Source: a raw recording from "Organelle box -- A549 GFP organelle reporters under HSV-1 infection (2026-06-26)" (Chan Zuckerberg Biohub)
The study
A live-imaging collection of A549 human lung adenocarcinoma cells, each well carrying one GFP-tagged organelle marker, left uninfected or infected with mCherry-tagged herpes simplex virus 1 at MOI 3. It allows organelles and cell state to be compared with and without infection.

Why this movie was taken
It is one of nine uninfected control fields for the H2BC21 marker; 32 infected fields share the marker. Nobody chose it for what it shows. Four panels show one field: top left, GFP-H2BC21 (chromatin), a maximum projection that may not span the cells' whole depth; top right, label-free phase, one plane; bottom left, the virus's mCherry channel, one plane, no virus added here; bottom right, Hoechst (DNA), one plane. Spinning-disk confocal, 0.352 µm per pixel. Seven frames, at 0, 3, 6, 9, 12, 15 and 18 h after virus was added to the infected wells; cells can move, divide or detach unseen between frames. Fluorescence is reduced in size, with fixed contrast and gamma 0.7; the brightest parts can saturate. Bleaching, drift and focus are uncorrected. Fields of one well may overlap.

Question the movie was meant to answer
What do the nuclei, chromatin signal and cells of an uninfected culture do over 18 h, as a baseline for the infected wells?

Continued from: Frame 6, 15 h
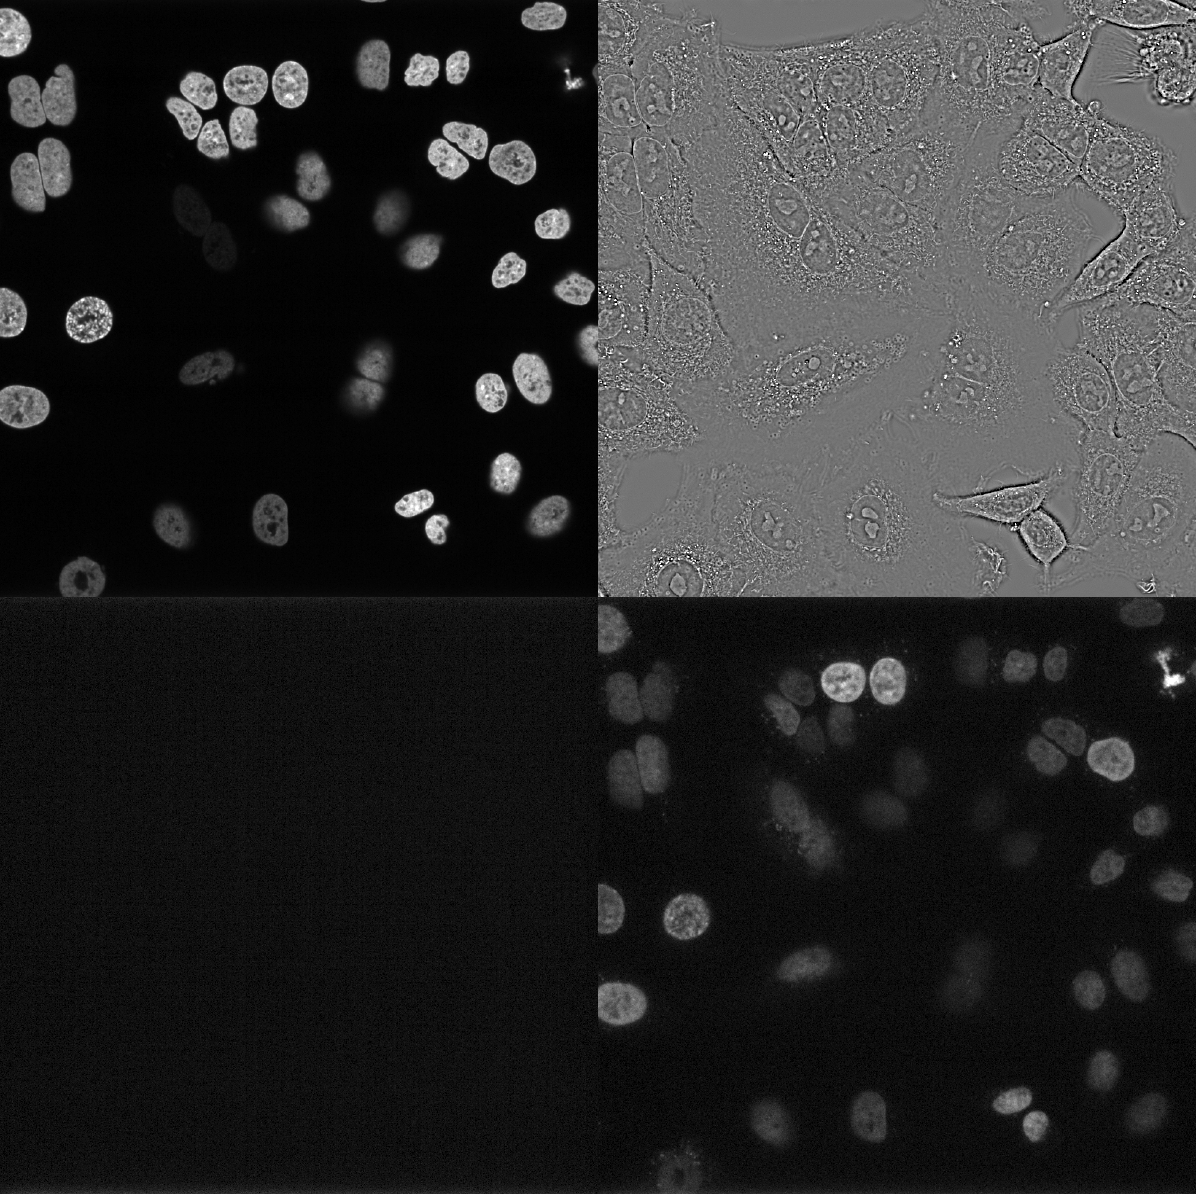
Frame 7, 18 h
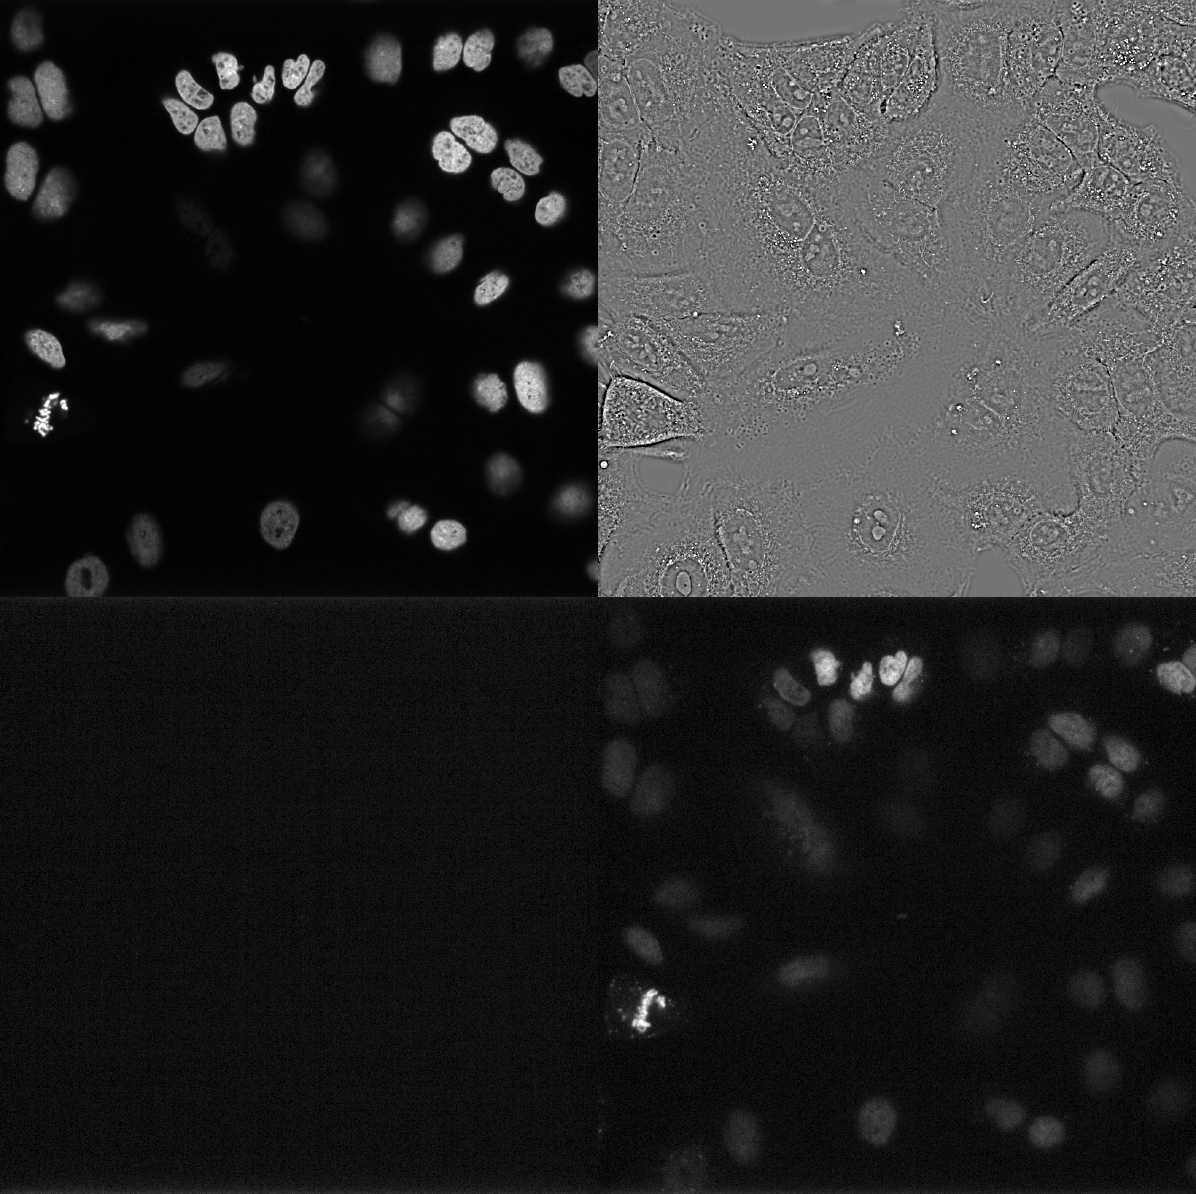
The culture is still dividing at 18 h. At the left, the 15 h prophase nucleus is gone. Three small or elongated nuclei in flattened cells now lie where it and a neighbour at the field edge were, so it has probably divided, though which two are its daughters is uncertain; two of the three are dim and blurred. Below them, a large oval nucleus has probably become the loose bar of saturated H2BC21 clumps, matched by Hoechst. Some chromosomes lie off the main row, fitting prometaphase as the spindle gathers them.

Two large nuclei in the upper cluster have become four smaller, irregular ones, and one in the right-hand chain has become two. In the cluster, two probable sisters carry small chromatin buds on facing sides, possibly remnants of a bridge or lagging chromosome. The cluster's parents were Hoechst-bright at 15 h but had been since 3 h, so their brightness probably reflects dye uptake or retention more than late replication.

At the upper right, the two-lobed, blebbing cell is gone. Adjoining nuclei and spread cells occupy its place, the clearest one irregular and cleft, favouring completed mitosis over death, though neighbours could have moved in. The spindly lower pair has spread; its notched nucleus has probably rounded, while its sister looks lobed. Several central nuclei blur, probably from focus. mCherry stays at background, so repeated division and transient nuclear irregularity form this field's uninfected baseline.

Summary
A549 cells move through interphase, mitosis and early G1. GFP-H2BC21 reports chromatin position and compaction, and Hoechst checks it against DNA. All clear nuclei were in interphase at 0 h. A probable prometaphase cell at 3 h had two daughters by 6 h. At 9 h one cell held a metaphase plate, while four large nuclei, and probably a fifth, had become pairs. A cell caught in late anaphase or early telophase at 12 h had two decondensed nuclei in flattened cells by 15 h, when another cell probably had a chromatin bridge. A probable prophase nucleus at 15 h had apparently divided by 18 h, when another cell was in probable prometaphase. Cells thus condensed, separated and reopened their chromatin and respread within one or two 3 h intervals. Many new nuclei began small and lobed, then smoothed as they probably expanded in G1. In-field nuclei rose from about 32 to about 50, division being the main visible cause, though migration across the edges also counts. The open substrate mostly closed, from roughly 30% of the field to about 5%, as cells spread and multiplied.

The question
The movie answers it partly, and clearly for the main point: uninfected nuclei keep cycling to 18 h, with no confirmed death. Interphase H2BC21 fills nuclei around nucleoli (0 h). Saturated clumps, plates and paired bars are ordinary mitosis (3, 9, 12, 18 h), and small lobed nuclei mostly follow division (6, 9, 15, 18 h). Rounding, retraction fibres and a blebbing cell (15 h) also occur without virus; mCherry stays at background throughout. Refractile blebs without DNA at the edge (3 h) may be a dying cell's debris, and a second uninfected field of this well does contain a blebbing cell with fragmented DNA, so some death belongs to the baseline. In one infected field, by contrast, many nuclei have become hollow H2BC21 rims by 12 h, a pattern absent here. Three-hour gaps hide most mitoses and make lineages inferred. Drifting focus, uncorrected bleaching and saturation prevent reliable intensity baselines, and one field cannot give variation or a death rate.

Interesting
1. Some nuclei stay paired. The GFP-poor pair remained together, undivided, for 18 h, and the central daughters' nuclei abutted at 15 and 18 h after appearing separate at 12 h. This could mean failed cytokinesis and binucleate cells, or simply adhering sisters. Confidence is low; a membrane dye and faster imaging would decide.

2. The lower-left nucleus kept a central void for 18 h without dividing, about 21 to 26 µm² from 6 h on. An oval body in phase fills it, making a large nucleolus the best reading; a cytoplasmic invagination is less likely. The void's persistence is fairly certain, its identity is not. Fibrillarin and lamin staining with z-stacks would test it.

3. One broad cell's refractile vesicles gathered near its nucleus by 6 h and spread along an elongated cell by 15 h. They may be lipid droplets, lysosomes or lamellar bodies, transported on microtubules or carried along by cell reshaping. Redistribution is fairly clear, though focus alters their contrast; the cause is a guess. BODIPY and LysoTracker, with nocodazole, would test this.

4. Some uninfected mitoses may missegregate. A DNA strand joined the two masses of the pinched cell at 15 h, and two probable sisters bore facing chromatin buds at 18 h. In HeLa cells under replication stress, bridges and lagging chromatids yield micronuclei and buds (PMC2851613). Confidence is moderate for the strand, low for the buds; imaging every few minutes with z-stacks would decide.

